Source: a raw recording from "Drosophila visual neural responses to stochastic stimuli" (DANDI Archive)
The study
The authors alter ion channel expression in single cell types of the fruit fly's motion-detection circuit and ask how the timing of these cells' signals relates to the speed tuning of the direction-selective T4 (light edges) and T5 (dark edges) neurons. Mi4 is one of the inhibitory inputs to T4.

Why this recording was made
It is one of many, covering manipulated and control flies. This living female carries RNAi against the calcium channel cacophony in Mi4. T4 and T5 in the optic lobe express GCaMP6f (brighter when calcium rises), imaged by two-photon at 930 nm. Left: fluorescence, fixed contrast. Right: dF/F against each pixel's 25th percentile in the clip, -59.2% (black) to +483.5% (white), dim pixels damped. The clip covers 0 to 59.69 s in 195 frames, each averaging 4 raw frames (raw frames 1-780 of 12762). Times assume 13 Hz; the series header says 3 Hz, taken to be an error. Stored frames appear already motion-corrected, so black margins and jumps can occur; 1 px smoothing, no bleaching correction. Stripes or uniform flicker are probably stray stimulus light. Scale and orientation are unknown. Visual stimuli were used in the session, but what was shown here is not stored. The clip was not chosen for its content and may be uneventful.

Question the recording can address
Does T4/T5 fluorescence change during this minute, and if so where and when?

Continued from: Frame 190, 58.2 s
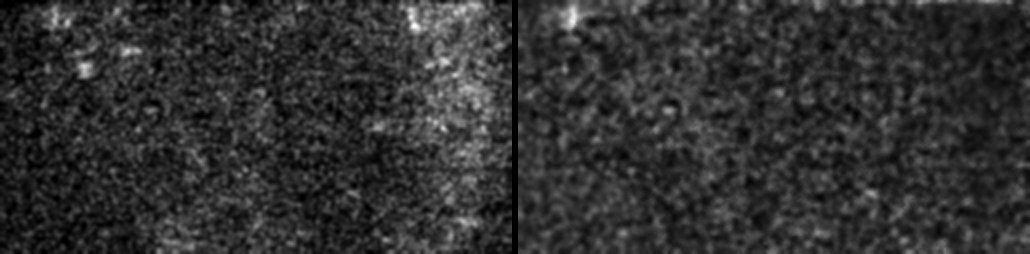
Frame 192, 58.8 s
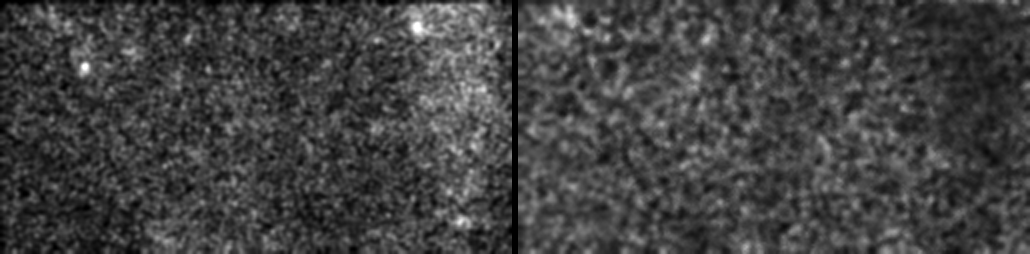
The small group of T4/T5 processes beyond the compact spots peaks and then declines, which strengthens the case for a local calcium response. Its patch at the field edge, growing since 57.5 s, is strongest at 58.5 s in both raw fluorescence and dF/F, then falls to about half by 58.8 s while a trace persists in dF/F. Brightness lasting more than a second in one place is not photon noise, and fading against a rising background argues against stray light. Unlike the travelling events, this patch shows no clear displacement. The fly's stimulus may have excited only a few columns here, or the activity may continue outside the field.

A depth shift could also broaden and dim a labelled process, but the band and the compact spots keep their pattern, and the spots' flicker is no larger than before. Background light keeps climbing and has reached nearly half of its earlier maximum, consistent with a display that is brightening again and not with shared T4/T5 excitation. A Mi4 effect remains unreadable.

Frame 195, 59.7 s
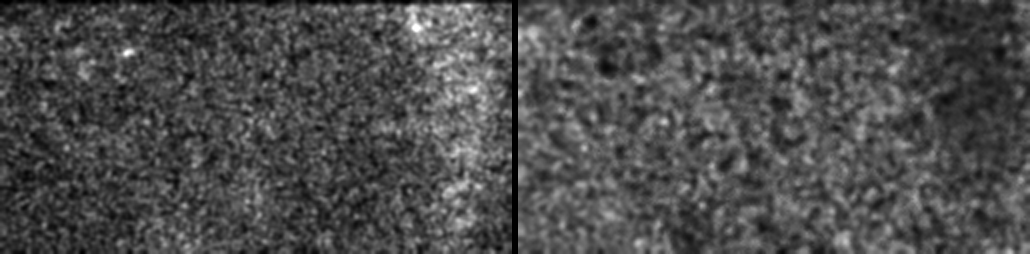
The small group of T4/T5 processes at the field edge finishes its brief response, and no new travelling activity follows before the clip ends. A weak dF/F trace lingers there at 59.1 s, is close to the grain at 59.4 s and gone by 59.7 s. A decline over roughly a second suits GCaMP6f decay after a short calcium rise, though a process leaving focus would look similar. The main compact spot dims while its neighbour stands out at 59.7 s, and both sites stay dark in dF/F, so noise or slight movement is likelier than a handover of activity.

Background light is still rising, by the same amount in labelled and unlabelled areas, as stray light would.

Over this minute, T4/T5 fluorescence does change locally: travelling responses at 12–14, 24–26, 33–35 and 45–48 s, with weaker responses beyond the compact spots at about 9.5 and 57.5–59 s. The first two ran inward from the field edge and the next two outward, each while the display's light was changing. These suit retinotopic motion detectors swept by edges in opposite directions, but one fly without its stimulus record cannot show how Mi4 knockdown alters timing or speed tuning.

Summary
T4 and T5 neurons compare inputs from neighbouring points in space and respond to motion in a preferred direction, T4 to light edges and T5 to dark ones. Mi4 inhibits T4; cacophony knockdown should weaken or reshape that inhibition if effective.

The population was near rest at 0–8 s. Compact activity then travelled through tissue that is dim at rest, at 11.7–14.5, 23.7–26.8, 32.9–35.4 and 45.2–47.7 s, each central front taking about 2–3 s. The first two ran inward from the field edge; the last two ran outward. A patch beyond the compact spots rose weakly at 9.5–9.8 s and again at 57.5–59.1 s. On both bright plateaus and in the dark between, the cells looked quiet.

Background light rose from about 8.3 to 14 s, fell from 20.6 to 27 s, rose from 33 to 38.5 s, fell from about 45 to 50.5 s and rose again from 57 s. It changed equally in labelled tissue and unlabelled background, so it is stray stimulus light and not shared calcium.

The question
Yes, with limits. T4/T5 fluorescence changes locally and briefly, mainly in the dim tissue between the compact spots and the broad band, where raw fluorescence and dF/F rise together and activity moves while the landmarks stay nearly still. The four travelling events all fall within or at the edge of slow background changes. Of the frames shown again, 34.5 s catches such a patch; 0.0, 20.0, 48.0 and 59.7 s show none beyond a weak remnant at 48.0 s. Other flies of the dataset, including a genetic control and another Mi4 knockdown fly, have background changes and local responses at similar times, so the responses are very probably visually driven. Depth movement is not wholly excluded. Without the stimulus record and a comparison across many flies, nothing can be concluded about Mi4 or speed tuning.

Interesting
1. The display probably showed light edges (rising light) and dark edges (falling light), first sweeping one way and then the other. At 24–26 s three fronts ran inward, two of them converging; at 45–48 s they ran back along much the same paths in reverse order, spreading apart. I am fairly sure of the reversal; the edges are inferred. Logged stimuli would test this.

2. The central region answered both rising and falling light, but the inward and outward events ran along slightly offset strips. In other work, T4 and T5 axons with the same preferred direction share a lobula plate layer (PMC5582866), so the strips may be neighbouring layers. The side fronts appeared only as light fell, and the patch beyond the spots only as it rose, as sites dominated by T5 or T4 might. Confidence is low to moderate; separate T4 and T5 driver lines with a structural marker would test it.

3. The bright band never responded visibly. It may hold processes viewing another part of space, preferring another direction, or having high indicator at rest. I am fairly sure of the contrast, unsure of its cause. Receptive-field mapping across directions, with a calcium-independent marker, could separate these.

